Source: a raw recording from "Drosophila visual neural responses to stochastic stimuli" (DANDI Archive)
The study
The authors alter ion channel expression in single neuron types of the Drosophila motion-detection circuit and ask how the timing of excitatory and inhibitory inputs affects the speed tuning of the direction-selective T4 and T5 cells. T4 receives excitation from Mi1 and Tm3 and inhibition from Mi4 and CT1.

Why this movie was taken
It is one of many recordings made to measure visual responses of individual cell types in control and manipulated flies. Two-photon imaging (930 nm) of the optic lobe of a living female fly shows Tm3 neurons with GCaMP6f, brighter as calcium rises; the fly carries RNAi against the calcium channel cacophony in Mi1. There is one fluorescence panel. The session used visual stimuli, but what was shown during this clip is not stored. It is an excerpt (raw frames 9051-9830 of 11577), 195 frames from 0 to 59.69 s, each averaging 4 raw frames (about 0.31 s), so faster changes are blurred. Times assume 13 Hz; a series header says 3 Hz, taken to be an error. Frames appear already motion-corrected, so black margins and jumps may occur; uniform flicker or horizontal stripes are probably stray stimulus light. Contrast is fixed; scale is not recorded; orientation may be rotated or mirrored.

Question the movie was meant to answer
How, if at all, does calcium in Tm3 neurons vary over time and across the field during visual stimulation in this genotype?

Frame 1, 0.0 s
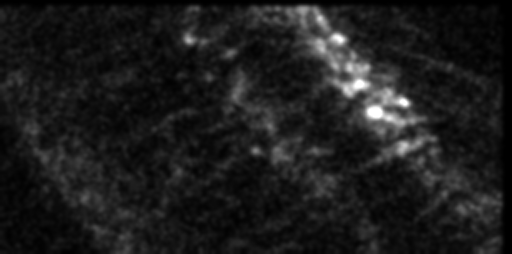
Tm3 neurons are columnar cells of the fly's ON pathway, and here GCaMP6f reports the calcium in their arbors. In other work, photoreceptors drive the lamina neuron L1, whose glutamate inhibits its targets. Brightening reduces that inhibition, so Tm3 depolarizes, calcium enters, and its cholinergic terminals excite T4 dendrites in medulla layer M10. Each Tm3 pools several neighbouring columns and extends through the medulla to the lobula. T4 compares this excitation with Mi1's and with inhibition from Mi4 and CT1. Here the RNAi targets the Cacophony calcium channel in Mi1, not in Tm3. It probably weakens Mi1 transmitter release, so the recording asks whether Tm3 still responds, or changes indirectly through circuit connections.

At this moment the Tm3 arbors differ strongly in signal: one oblique band holds a chain of bright, bouton-like varicosities, while two roughly parallel bands are much fainter. These bands are probably arbors in different neuropil layers, and the faint threads between them probably neurites linking layers, but which layer is which cannot be settled from this view. The brightest varicosities may hold high calcium, or simply more indicator or better focus. One frame gives no baseline, so only brightening and fading over time will reveal activity.

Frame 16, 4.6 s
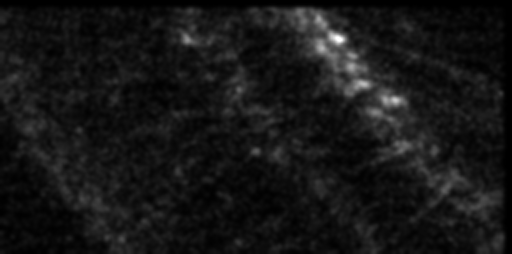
Tm3 calcium probably rises and falls within seconds here, most clearly in a group of varicosities midway along the bright band. The brightest one loses nearly half its signal within 0.6 s, partly recovers at 0.9–1.2 s, dips again at 1.5 s, is bright from 1.8 to 3.7 s with its maximum at 3.4 s, and has fallen to about a third of that maximum by 4.6 s. In other neurons GCaMP6f decays within a few hundred milliseconds, so it could follow such a cycle. Its immediate neighbours rise and fall with it, while a varicosity farther up the band is weakest around 2.5 s and bright at 4.6 s, so the band does not simply brighten and dim as a unit.

Tm3 cells viewing different points could be depolarized at different times as local luminance changes, which would suggest that Tm3 remains active despite the Mi1 knockdown. However, thin neurites also come in and out of view, so slight focal shifts could explain part of this. Without the stimulus record, a visual response is unproven.

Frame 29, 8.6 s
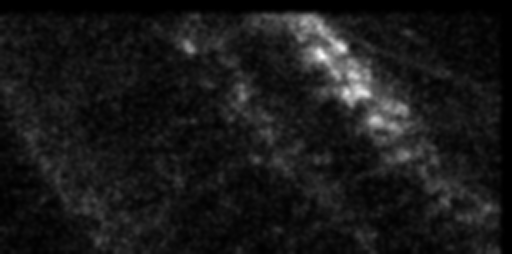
Tm3 activity probably shifts here from one set of arbors to another. The mid-band inner- and outer-edge varicosities stay low together from 4.9 to about 6.2 s, near a third to a half of their 3.4 s peak, and regain only part of that signal by 8.3–8.6 s. Because the two follow the same course, they probably belong to one Tm3 cell or to neighbours with shared input.

Farther up the band, an inner varicosity leads instead. It brightens with the cluster below it at 5.2 s, weakens to 6.8 s, and is bright again from 7.4 to 8.3 s. The stretch of the nearest fainter band that faces these arbors brightens slightly at the same moments, as expected if the same columnar cells arborize in both layers. Thin neurites fade at 6.8 s and return, so a focal shift may deepen that dip, and movement softens the tissue at 8.6 s. A uniform change of focus would not easily raise one part of the band while its neighbour stays low, so local calcium is the better reading, though nothing here proves that a stimulus drove it.

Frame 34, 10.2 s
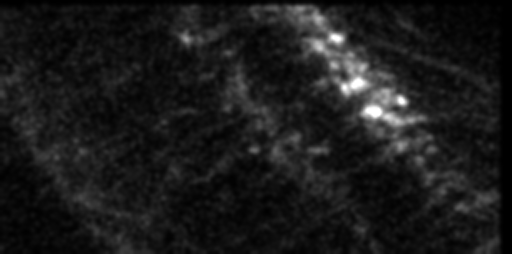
Tm3 calcium probably falls and then climbs steeply in the middle of the bright band. The inner-edge varicosity fades to its weakest around 9.2 s, recovers from 9.5 s and by 10.2 s is among the brightest in the field, at about three times its low. The cluster just above it and an outer-edge varicosity opposite also rise, mostly in the last 0.3 s. Such a fast, shared rise would fit neighbouring Tm3 arbors depolarizing together, perhaps as light increases over adjacent or overlapping receptive fields.

Farther up the band, the outer varicosity dips only modestly, while its inner neighbour weakens by 9.5 s and regains only part of its signal, so the rise is not uniform. The nearest fainter band also gains between 9.2 and 10.2 s, most in the lower stretch that faces the mid-band edge pair. That is expected if the same Tm3 cells arborize in both layers. Thin neurites beside the band sharpen at 10.2 s too, so better focus may exaggerate the rise.

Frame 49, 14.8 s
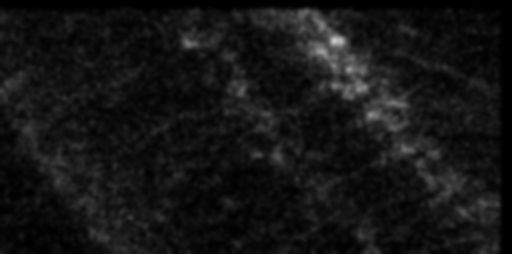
The middle Tm3 varicosities do not hold the high signal reached at 10.2 s. They fall to about half by 11.1 s, rise to a second, lower peak at 12.0 s, stay raised until 12.9 s and drop together by 13.5 s. Repeated short depolarizations followed by calcium clearance would fit this course. The outer varicosity farther up the band peaks at 11.4–12.0 s, so it partly shares the second rise.

At 14.2 s the cluster and the upper inner varicosity flicker back for one frame while the edge pair recovers little, and by 14.8 s the mid-band is near its lowest. The stretch of the nearest fainter band facing the edge pair follows the same slow course more weakly, raised from 11.4 to 12.9 s and low from 13.5 s. Parallel changes in two layers fit calcium in shared Tm3 cells. The mid-band arbor also changes shape by 14.8 s, so a small focal shift could contribute, and any effect of the Mi1 knockdown cannot be judged without a control.

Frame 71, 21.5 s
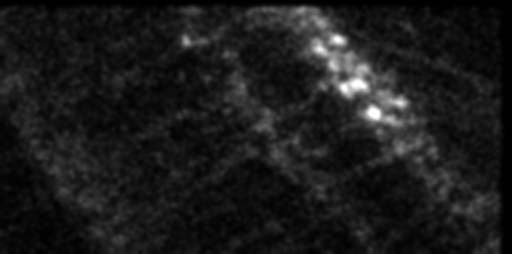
Tm3 calcium probably surges in one local group of arbors and then shifts to another. At 15.4 s, within a single 0.3 s frame, the upper inner varicosity and the mid-band cluster roughly double their signal while the edge pair stays low. They remain high until about 16.9 s. The stretch of the nearest fainter band facing them doubles in the same frame and fades by 17.2 s, and an oblique neurite beyond it shows up with the surge. Columnar Tm3 cells that arborize in both layers would give this pairing.

The upper inner varicosity dips at 17.8 s, rises again at 18.5 s and is very bright at 19.1–19.4 s, with the facing stretch following. After nearly the whole band weakens at 20.3 s, the mid-band edge pair climbs from 20.9 s and by 21.5 s outshines the upper inner varicosity. A lower stretch of the fainter band, facing the edge pair, gains with it. Because medulla columns map visual space, Tm3 cells at the two places could be following different local luminance. The cluster keeps a similar outline at 16.9 and 21.5 s while the two groups exchange brightness, which favours real calcium change over a shift of focus.

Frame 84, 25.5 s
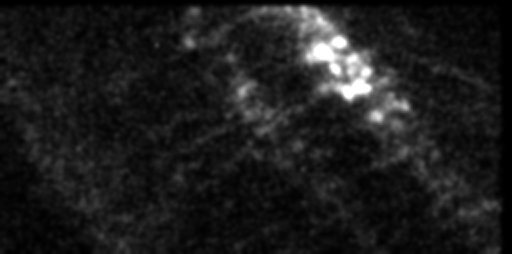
Tm3 calcium probably surges in one local group of arbors, the strongest rise so far. Much of the bright band dims by 22.2 s and stays fairly low through 24.3 s, although the outer varicosity farther up remains comparatively bright. Its inner neighbour and the mid-band cluster then brighten sharply at 24.9 s and peak around 25.2 s, where the upper inner varicosity reaches the display limit, so its true peak may be missed. The cluster is already slightly lower at 25.5 s. The mid-band inner-edge varicosity recovers only modestly, below its 21.5 s level, and the band beyond it does not rise. This is the same group that led at 15.4 s. Adjacent Tm3 cells may be depolarizing together as light increases in their part of visual space, with calcium building over about 0.6 s.

The stretch of the nearest fainter band facing the active arbors nearly doubles from 24.6 to 25.2 s, repeating the pairing seen at 15.4 s and supporting the idea that the same columnar cells arborize in both layers. A neurite between the bands also sharpens, so focus may contribute, but similar varicosity outlines at 21.5 and 24.9 s favour real calcium change.

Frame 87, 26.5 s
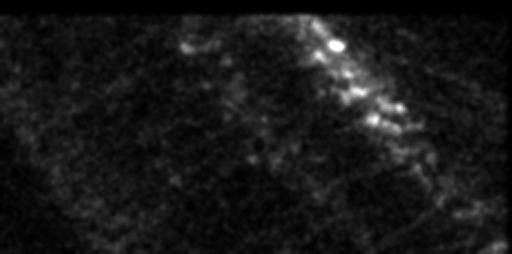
Tm3 calcium is probably being cleared from the arbors that surged, so this looks like a transient. The upper inner varicosity and the mid-band cluster dim stepwise from 25.8 s and are far weaker by 26.5 s, while the outer varicosity beside them stays bright. Tm3 responds transiently to light increments in other work, so depolarization may have ended, with pumps and exchangers removing calcium over roughly a second, slower than GCaMP6f decay alone would require.

The facing stretch of the nearest fainter band fades over the same period, which strengthens the suggestion that the same cells supply both layers. Farther down the bright band, the inner- and outer-edge varicosities are weaker through 26.2 s, then brighten at 26.5 s, perhaps as Tm3 cells viewing another point become active.

However, the neurite between the bands disappears, another appears beyond the band's lower end, and the corrected field shifts. A changed focal plane could therefore explain part of the fading and much of the late rise.

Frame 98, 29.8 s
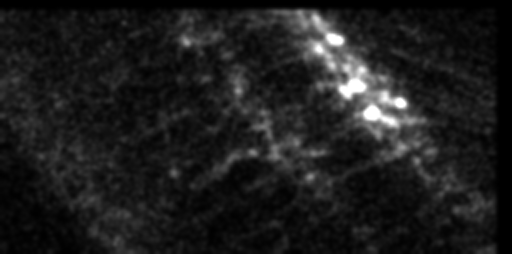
Tm3 calcium probably jumps in the mid-band edge arbors at the end of their quiet period. The inner- and outer-edge varicosities that brightened at 26.5 s have faded by 27.1 s and stay weak to 29.5 s, apart from a small rise at 28.0–28.3 s. At that moment the cluster above them brightens for about 0.6 s, and since it does so before movement blurs the tissue at 28.3 s, this may be a brief local transient. By 29.8 s, within a single 0.3 s frame, the inner-edge varicosity roughly triples and the outer-edge varicosity and cluster become very bright. The upper inner varicosity, which led the 25.2 s surge, gains much less, so a different set of Tm3 arbors now dominates, perhaps because light has increased in another part of visual space. The outer varicosity beside it stays bright, but at the display limit, which could hide changes.

The mid-band outlines resemble those at 26.5 s yet are far brighter, favouring real calcium entry. The lower stretch of the nearest fainter band, facing the edge pair, about doubles in the same frame, and branched neurites in and beside it appear. Calcium spreading through the same Tm3 cells would reveal all of these together, although a returning focal plane could add to the effect.

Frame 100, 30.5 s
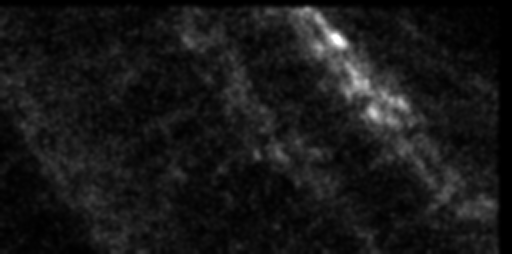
Tm3 calcium probably begins to fall almost as soon as the mid-band jump is reached, so this looks like another short transient, although movement hides how it ends. By 30.2 s the upper inner varicosity and part of the mid-band cluster have dimmed, and the inner- and outer-edge varicosities have shrunk but remain bright. Their positions and sharp outlines are largely kept, so this first step fits calcium clearance after a brief depolarization. The branched neurites in and beside the nearest fainter band fade at the same time, as expected if the same Tm3 processes had carried the calcium rise, but a small focal shift would also remove them.

The steeper drop at 30.5 s is weaker evidence. The mid-band varicosities dim and lose their separate outlines, and even the steadily bright outer varicosity is drawn out along the band, so tissue movement probably accounts for much of it.

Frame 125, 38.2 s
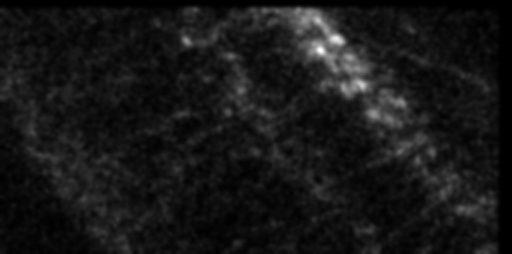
Tm3 calcium probably stays high, or is repeatedly renewed, in the mid-band edge arbors for nearly five seconds before falling. The edge varicosities dip between bright moments at 31.1, 31.7, 32.6 and 34.5 s but stay well above their earlier low, while the cluster above them peaks at 32.3–32.9 and 34.5 s. This weakens my 30.5 s reading of a short transient, since movement may have only hidden an ongoing response. The far lower end of the bright band also brightens, peaking at 31.1 s, so arbors there follow the edge pair's 29.8 s jump by about a second. The nearest fainter band and an oblique neurite beside it are clearest at 32.6 s, as shared Tm3 processes would predict.

By 35.7 s the mid-band varicosities have dimmed sharply, and the edge pair remains mostly weak through 38.2 s, perhaps because depolarization ended and calcium was cleared. Activity then moves to the other group. At 36.3–36.6 s the upper inner varicosity and the cluster surge together with the facing stretch of the fainter band, dip by 37.2 s, and partly recover at 37.5–37.8 s. Fine neurites remain visible during that surge, so blur does not explain why the edge pair stays low. Without stimulus timing, light-driven activity remains a guess.

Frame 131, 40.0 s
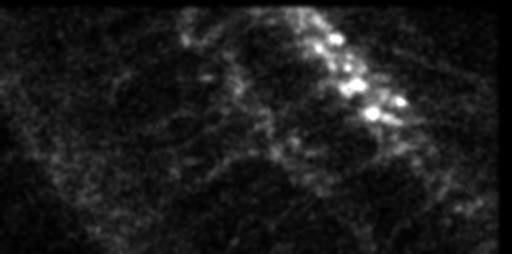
Tm3 calcium probably surges again in the mid-band edge arbors after a quiet spell. The inner- and outer-edge varicosities stay weak through 39.1 s while the upper inner varicosity is bright, movement blurs the tissue at 39.4 s, and by 39.7 s both edge varicosities are bright, as is the cluster above them. They gain further by 40.0 s while the upper inner varicosity dims, so activity shifts along the band rather than rising everywhere. This fits Tm3 cells viewing one region depolarizing together, with calcium accumulating over at least two frames. The cluster keeps a similar outline from 39.1 to 40.0 s, favouring real calcium entry.

The stretch of the nearest fainter band facing the edge pair gains bright spots and neurites mainly at 40.0 s, which could be calcium in another layer of the same cells, or refocusing after the movement. Similar mid-band rises peaked near 10.2, 21.5 and 29.8 s, and the upper inner group surged in between, near 15.4, 25.2 and 36.3 s. Tm3 arbors in other flies of this study, including a control, also cycle about every 10 s. A repeating stimulus that reaches the two groups at different times is therefore likely, though its record is missing.

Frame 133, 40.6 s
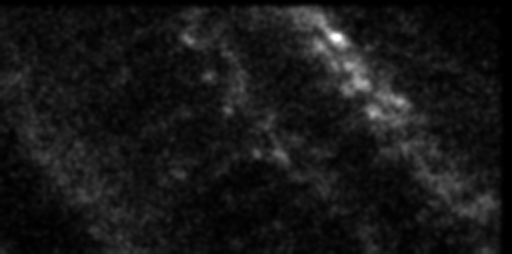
Tm3 calcium probably starts to fall as soon as the mid-band surge peaks, but a changing focal plane seems to account for much of the loss. By 40.3 s the mid-band cluster and the upper inner varicosity have dimmed strongly, while the inner- and outer-edge varicosities fade less and the upper outer one stays bright. Depolarization may have ended sooner in some Tm3 arbors than in others, and a drop within 0.3–0.6 s is within reach of GCaMP6f decay. However, the cluster also changes outline, and different puncta appear in the nearest fainter band.

By 40.6 s the edge pair has weakened too, fine neurites have vanished and the varicosities look softer, whereas the far lower end of the bright band shows slightly more diffuse signal. That opposite change argues against a uniform loss of signal and fits a tilted or shifted plane, though other Tm3 cells could be activating there. The surge may therefore have been brief, but its true decay cannot be read from these frames.

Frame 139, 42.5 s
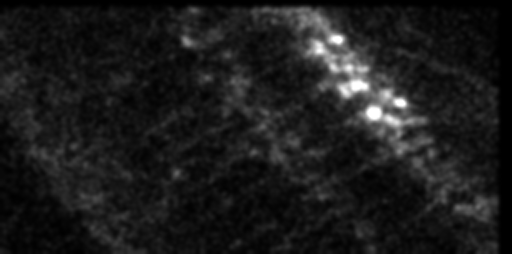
Tm3 calcium probably builds again in the mid-band arbors, this time over almost two seconds rather than in a single jump. The inner-edge varicosity strengthens from 40.9 s, is bright by 41.5 s and is the strongest in the field at 42.5 s. The cluster above it climbs to 41.5 s, softens at 41.8 s, and then rises further. The upper inner varicosity gains most in the last 0.3 s. Continued or repeated depolarization of neighbouring Tm3 cells could produce this stepwise build-up.

The far lower end of the bright band, only diffuse at 40.6 s, more than doubles into distinct varicosities at 40.9 s, its strongest event so far, and then fades over about a second. It peaks about a second after the edge pair's 40.0 s maximum, as it did after the 29.8 s jump. Tm3 cells there may be driven slightly later, as if light changed across visual space, but a tilted plane returning to focus could contribute. The lower stretch of the nearest fainter band, facing the edge pair, stays raised through this build-up compared with the quiet seconds before 39.4 s, while the stretch higher up stays low. That is consistent with each group of Tm3 cells supplying both layers in its own columns.

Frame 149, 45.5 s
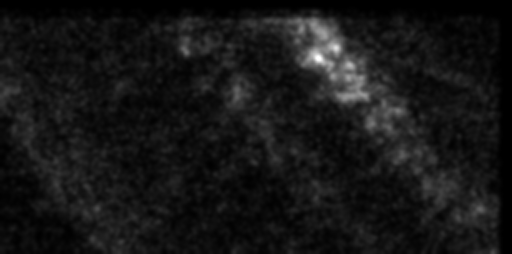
Tm3 calcium probably falls in the mid-band arbors after staying elevated, or being renewed, for about 1.5 s. The cluster and edge pair dip at 42.8–43.1 s and recover by 43.4 s. At 44.0 s the inner-edge varicosity is already weaker while the cluster is still bright, and by 44.6 s all of them have dropped steeply. The upper outer varicosity stays sharp and bright, and fine neurites remain visible in and beside the nearest fainter band, so this drop is better explained by calcium clearance after local depolarization ends than by overall defocus. The cluster's slight recovery at 44.9 s does not reverse it.

The change at 45.2–45.5 s is harder to read. The upper inner varicosity rises from its 44.6 s low, and the facing stretch of the nearest fainter band gains with it, while the edge pair keeps falling, as if activity were passing to the upper group again. However, the persistently bright upper outer varicosity dims, the mid-band varicosities merge and fine neurites disappear. Tissue movement or a new focal plane therefore contributes, and the upper group's rise is only tentative.

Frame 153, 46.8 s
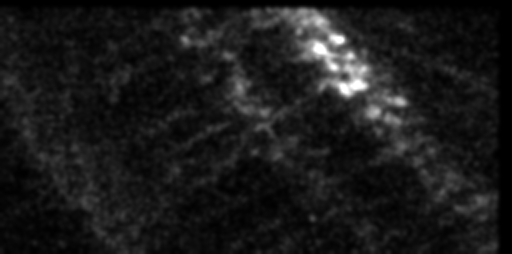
Tm3 calcium probably surges again in the upper inner varicosity and the mid-band cluster, the pairing that led the 25.5 s rise. The upper outer varicosity is sharp again by 45.8 s and fine neurites reappear by 46.2 s, so recovery from movement explains the early change. The main jump comes afterward, at 46.5 s, with similar varicosity outlines before and after, which favours calcium entry as adjacent Tm3 cells depolarize together, perhaps to a local light increase.

By 46.8 s the upper inner varicosity has stopped gaining, while the cluster's lower end stays very bright and the varicosities just beyond it strengthen. Activity may be reaching Tm3 arbors in neighbouring columns slightly later, though one frame of lag is weak evidence.

A thin neurite now runs from the cluster toward a branch point at the nearest fainter band, whose facing stretch also brightens. This supports the idea that the same cells supply both layers, but a small focal shift could also have revealed it.

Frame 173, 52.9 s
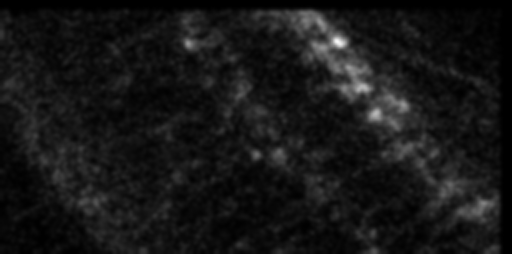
Tm3 calcium probably stays high, or is repeatedly renewed, in the upper group for almost four seconds after the 46.5 s surge, and then activity passes to the edge pair. The upper inner varicosity is still near its maximum at 47.4 s and dips at 48.9 s, but it is bright again at 48.6, 49.2 and 50.2 s before dropping sharply at 50.5 s. The cluster fluctuates at a lower level after 47.7 s. Movement blurs the band at 49.8 s. At 50.2 s the edge pair briefly brightens too, and at 50.8 s both groups are weak in sharp focus, so clearance is a better explanation than blur for that low.

The cluster's lower end and the edge pair then climb from 51.4 s and peak at 52.0 s, the upper inner varicosity gaining less, and have fallen by 52.9 s. Their arrangement is largely preserved, favouring a calcium transient in neighbouring Tm3 cells, perhaps driven by local light. The far lower end of the bright band brightens at 52.3 s, just after the edge pair's peak. The stretch of the nearest fainter band facing the edge pair is only modestly raised through 50.2–52.3 s, and two of its puncta stand out as the mid-band fades, so the two layers need not follow each other exactly.

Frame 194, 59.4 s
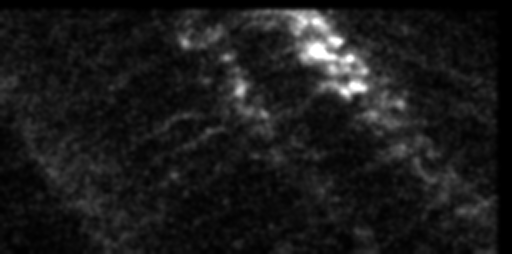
Tm3 calcium probably surges twice more in the upper inner varicosity and mid-band cluster, the group that led at 25.2 and 46.5 s. First the edge pair is moderately bright at 53.5–54.8 s and weakens by 55.1 s. The upper inner varicosity and cluster then brighten at 55.4 s and strongly at 55.7 s, with the facing stretch of the nearest fainter band, just before movement streaks the band at 56.0 s. Both groups are fairly bright together at 56.6–56.9 s and low by 58.2–58.5 s. Between 59.1 and 59.4 s, in one frame, the upper inner varicosity and cluster become very bright again, while the edge pair just beyond stays weak. This boundary fits adjacent Tm3 cells depolarizing together, perhaps as light increases in their part of visual space.

The facing stretch of the nearest fainter band about doubles with the 59.4 s surge, and neurites appear beyond it and from the cluster's lower end toward it. This supports the same cells supplying both layers in one set of columns, with the edge pair matched to a lower stretch. Cluster outlines also change, so a tilted focal plane may contribute. Tm3 seems active despite the Mi1 knockdown, but without the stimulus record its effect remains unknown.

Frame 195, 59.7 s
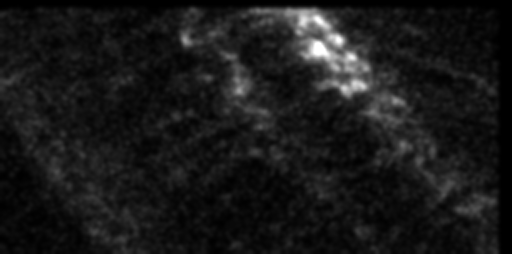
Tm3 calcium may be starting to fall from its latest surge, but one frame is not enough to show a decay. The mid-band cluster dims, most clearly at its lower end, and the upper inner varicosity's bright area shrinks, though its core stays very bright. The upper outer varicosity holds its signal. Because the cluster keeps its general arrangement, this fits calcium beginning to clear as local depolarization wanes, and GCaMP6f is fast enough to report it.

The facing stretch of the nearest fainter band fades too, as shared Tm3 processes would predict. However, the neurites beyond it and the one leading from the cluster nearly vanish, while a different thin process becomes clearer outside the bright band, so the focal plane has probably shifted.

The clip therefore ends with Tm3 calcium still high in one local group of arbors. It supports local, recurring Tm3 activity in this genotype, but not its cause or any effect of the Mi1 knockdown.

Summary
Tm3 neurons carry ON signals through the medulla and, in other work, excite T4 dendrites. T4 weighs this input against Mi1 excitation and Mi4 and CT1 inhibition. GCaMP6f reports Tm3 calcium, which rises when the cells depolarize and falls as calcium is cleared.

Two groups of Tm3 arbors along one bright band take turns. The mid-band edge pair is bright at 0–3.7, 10–13, 21–22, 30–35, 40–44 and 51–55 s. The upper inner varicosity is brightest around 15.4–16.9, 19, 24.9–25.8, 36.3–39.7, 46.5–50.2, 55.7 and 59.4 s. Surges can rise within one 0.3 s frame, and activity is often renewed for several seconds. The cluster between the groups joins both. Each group also brightens with its own stretch of the nearest fainter band: the upper inner varicosity with the upper stretch (correlation 0.84), the edge pair with a lower one (about 0.8). The far lower end brightens briefly around 31.1, 40.9 and 52.3 s, within about a second after edge-pair peaks. Movement blurs the tissue at 30.5, 45.5, 49.8 and 56.0 s, so those moments say little about calcium.

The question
The movie answers this largely. Tm3 calcium varies over time and across the field in this genotype, recurring about every 10 s. The two groups are nearly uncorrelated frame by frame (correlation −0.1) and alternate by roughly 5 s: the upper inner varicosity averages higher, and the edge pair lower, in every second 5 s block. Image sharpness and sideways shifts show no clear 10 s cycle, so these do not explain the alternation, though unseen focal shifts may exaggerate single events. Tm3 arbors in other flies of this study also cycle at about 10 s, clearly in one control and weakly in another, and in flies with the same Mi1 knockdown. A repeating stimulus is therefore probably the driver, though its record is missing. Tm3 is active despite the Mi1 knockdown. Whether its responses are smaller or slower cannot be said, because flies differ widely even within a genotype, and the stimulus in each clip is unknown.

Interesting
First, the two groups alternate, whereas in the clearest control most active arbors rise together. The groups may view parts of the scene that brighten at different times, or one may be excited during the stimulus and the other in the interval between. Confidence is high that they alternate, low about why. Receptive-field mapping with the stimulus record would test it.

Second, each group pairs with its own stretch of the nearest fainter band and with oblique neurites beyond it. This fits columnar Tm3 cells that arborize in several layers, with activity shared along each column. Confidence is fairly high for the pairing, moderate that single cells explain it. Sparse labelling with fast volumetric imaging would test it.

Third, the upper outer varicosity usually stays bright while its neighbours cycle. It could have high resting calcium, more indicator or another input, but its signal often reaches the display limit, which hides changes. Confidence is moderate that it differs, low about why. Reference-corrected or lifetime calcium imaging in darkness and during flashes would test it.

